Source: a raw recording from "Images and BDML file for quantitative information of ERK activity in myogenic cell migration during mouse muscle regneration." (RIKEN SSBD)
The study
Hindlimb muscle of live mice was injured with cardiotoxin and imaged by two-photon microscopy. At 3 days after injury, mice were imaged before and after injection of DMSO, a MEK inhibitor or a CDK inhibitor.

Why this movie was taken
It is one recording of many, made to follow myogenic cells under each treatment. This one is from an R26R-EKAREV/Pax7-CreERT2 mouse after intravenous palbociclib (CDK4/6 inhibitor, 1 mg/kg), per the file name; time since injection is unknown and no injection occurs in the movie. Green: nuclei of Pax7-lineage myogenic cells (satellite cells and progeny) with EKAREV-NLS; CFP and FRET are summed, so brightness does not report ERK activity. Magenta: tdKeima in non-recombined cells, mainly myofibres. Channel identities are inferred; autofluorescence and bleed-through are possible. Single panel, 3 frames at 0, 5 and 10 min, an excerpt; 0.795 µm per pixel. Each frame projects an 80 µm stack (green maximum, magenta mean), so depths overlap. Sideways drift was corrected; depth drift and tissue deformation remain, so nuclei can fade, appear or shift together. Bright objects may saturate; contrast is not comparable between movies.

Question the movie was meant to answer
How are myogenic nuclei arranged and shaped after CDK4/6 inhibitor injection, and do any move or change over 10 min?

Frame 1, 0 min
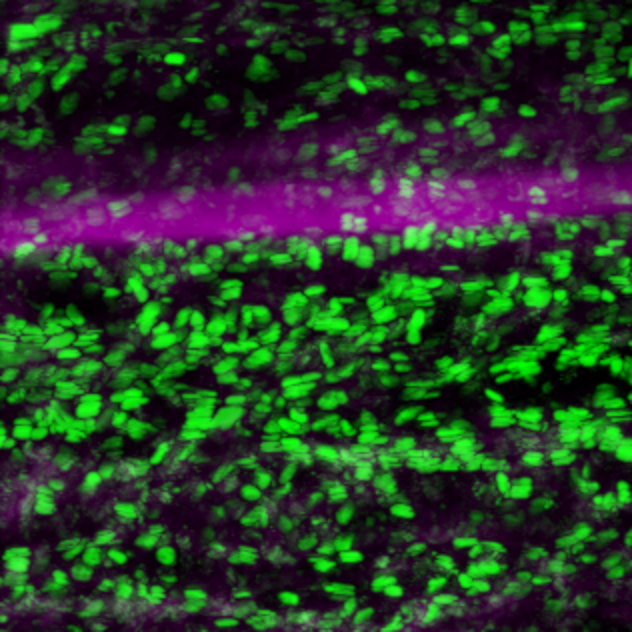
Skeletal muscle regenerates from satellite cells, Pax7-expressing stem cells lying between each myofibre and its basal lamina. From other work, cardiotoxin kills myofibres but largely spares these cells; by day 3 their progeny are dividing and migrating, mainly along the matrix remnants of dead fibres, called ghost fibres [PMC11106391], before most differentiate and fuse into new fibres. CDK4/6 normally inactivates Rb to let cells pass from G1 into S phase. Palbociclib blocks that step, so this recording can probe whether cells held back from cycling still move. Ten minutes is enough to see displacement, but too short to measure proliferation.

The muscle is already densely populated with EKAREV-NLS-labelled nuclei, an expansion that probably largely preceded the drug. About 70% of the nuclear profiles are clearly elongated, and about 60% of those lie within 30° of the axis of the one strongly tdKeima-positive myofibre, as expected if cells follow the remaining matrix tubes. Others are rounder or oblique, so alignment is incomplete. Stacked, striped profiles cannot be counted as side-by-side cells, because tissue motion during scanning can slice one nucleus into several and slant it. That bright fibre probably survived injury, while the scarcity of comparable fibres fits widespread loss. Nuclei overlapping it may sit on its surface or at another depth, since the stack is projected. Dark gaps may hold unlabelled cells, vessels or debris. A single frame cannot show motility or a drug effect.

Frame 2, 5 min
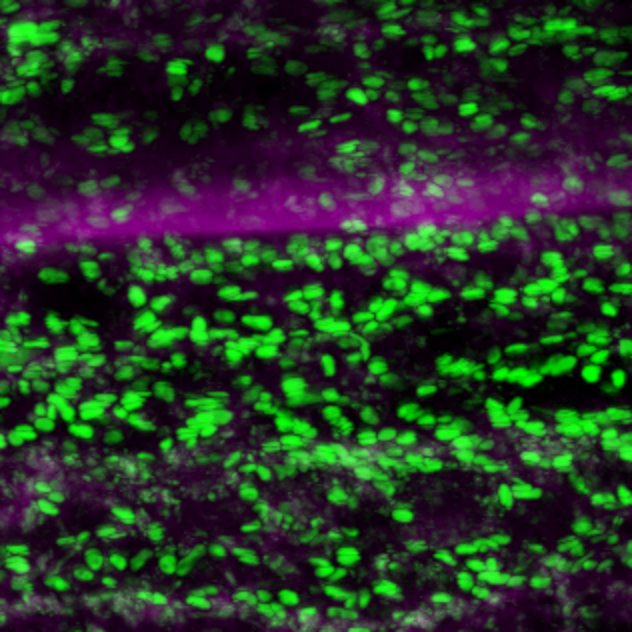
The injured tissue shifts or deforms as a whole in these 5 min, and this outweighs any crawling by its myogenic cells. Only about half of the bright nuclei can still be recognised at 5 min, in the dense tissue as much as beside the dark cleft. Nuclei along the surviving fibre are the best preserved, and the fibre itself hardly moves. On the sparser flank many nuclei shift together by about 4 to 8 µm toward the fibre, while in the dense tissue shifts differ from place to place. In other work, myogenic cells in injured mouse muscle migrate at about 28 µm per hour [PMC12917047], or 2 to 3 µm per interval. Shared shifts larger than that, with many nuclei lost at once, fit local deformation and a change of imaged depth better than migration.

Beside the dark cleft, groups regroup and two bright, rounder nuclei stand where there was almost no signal, probably brought into the stack the same way. Rounding alone does not show division. A thin, curved labelled profile nearby could be a nucleus squeezed between matrix or fibre remnants, or a non-nuclear structure.

Some side-by-side groups now resolve into fewer, plumper nuclei, while an isolated nucleus on the sparser flank that was solid is now striped. Oblique nuclei also change their prevailing slant. Tissue motion during scanning therefore shaped part of the apparent packing and tilt, and individual motility under palbociclib remains unresolved.

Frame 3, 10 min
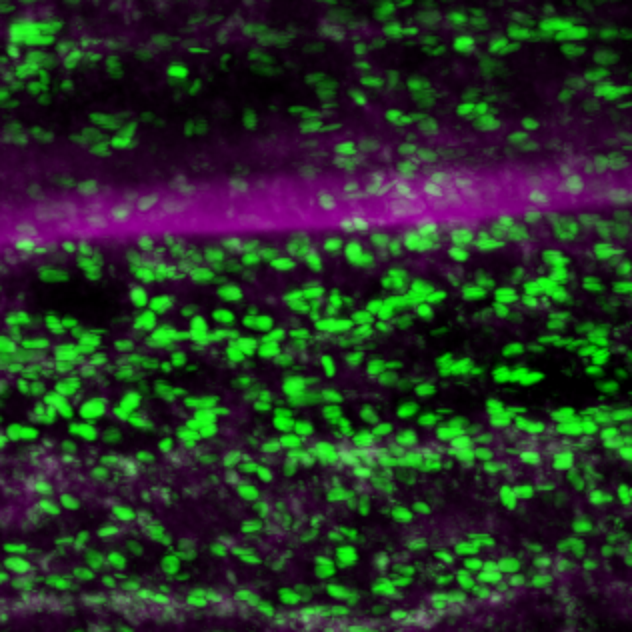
The myogenic population now holds still: about 85% of the bright nuclei are recognised again, with a typical shift near 1 µm, and only about a tenth of those move more than 2.4 µm relative to their neighbours. That is the distance expected in 5 min at the average speed of 28.5 µm per hour reported for myogenic cells in injured mouse muscle [PMC12917047]. Untreated muscle at the same stage is similarly still over such intervals, so this calm cannot be credited to palbociclib.

The clearest local exception is the dark cleft. The elongated group seen at 5 min is gone, and the two bright rounded nuclei are replaced by smaller, dimmer profiles within a few µm of the same places, while the cluster just beside them keeps its position and outline. A bright, round nucleus on the sparser flank, across the surviving fibre, also vanishes. Nuclei fading that fast most likely left the imaged depth as the tissue locally deformed. Cells loosely held in a fluid- or debris-filled space could also shift more than matrix-bound neighbours, but no path is visible. The thin curved profile has vanished too, so it remains unidentified.

Elsewhere, an isolated nucleus gains a dimmer, smaller neighbour without clearly becoming smaller itself. That favours arrival from another depth or nearby over division.

Over 10 min, then, these cells show no coordinated migration or clear mitosis. With no before-drug comparison of this field and only one steady interval, that neither shows nor excludes an effect of CDK4/6 inhibition on motility.

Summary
Satellite-cell progeny rebuild injured muscle by dividing, spreading along matrix left by dead myofibres, then differentiating and fusing, as known from other work. Palbociclib blocks CDK4/6, which normally helps these cells pass from G1 into S phase. At 0 min the muscle already holds a dense population of Pax7-lineage nuclei, mostly elongated, with about 60% of the elongated ones within 30° of the axis of one strongly tdKeima-positive fibre that probably survived injury. That expansion probably largely preceded the drug.

From 0 to 5 min the tissue shifts or deforms across the whole field: only about half of the bright nuclei stay recognisable, many on the sparser flank move together by 4 to 8 µm, and two rounded nuclei appear beside a dark cleft. Striping and slant of nuclei also change, so tissue motion shaped part of the apparent packing. From 5 to 10 min about 85% of bright nuclei are recognised again, with shifts near 1 µm, while an elongated group disappears from the cleft edge and the rounded nuclei give way to dimmer profiles. Local deformation or depth drift explains these changes better than crawling. No coordinated migration or clear mitosis is visible.

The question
The movie answers this partly. Arrangement is clear in all three frames: myogenic nuclei are dense, clustered and tend to align with the surviving fibre, with rounder and oblique nuclei among them. Individual shape is less certain, especially at 0 min, because of overlap and tissue motion. The change from 0 to 5 min is field-wide and cannot be read as cell movement. From 5 to 10 min nearly all recognisable nuclei stay in place, about as still as in untreated muscle of another mouse; the cleft edge is the clearest exception, and no nucleus can be followed along a path there. Slow crawling, cell-cycle arrest and any palbociclib effect remain unresolved, because the excerpt is short and has no before-drug comparison.

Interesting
1. Labelled nuclei are about 1.5 times denser, and brighter, on one side of the surviving fibre in all frames. This could reflect uneven injury or progenitor expansion. The asymmetry is clear, but its cause is uncertain, since depth and light scattering could contribute. Cleared whole muscle stained for Pax7, MyoD and laminin would test it.

2. Nuclei along the surviving fibre, including those lining its denser flank, are the best preserved in both intervals. They might be held at its surface, perhaps by its basal lamina, or belong to regenerating tissue beside it that simply deforms less. Confidence in contact is low in a projection. Optical sections with laminin and a membrane marker would show it.

3. One nucleus in the dense region lies nearly across the fibre axis, apparently persisting in all frames. Its cell might be crossing between matrix tubes, or be held by a vessel or debris. I am fairly sure of the orientation, but not the cause. Longer tracking with second-harmonic collagen imaging and a vessel label could separate these.

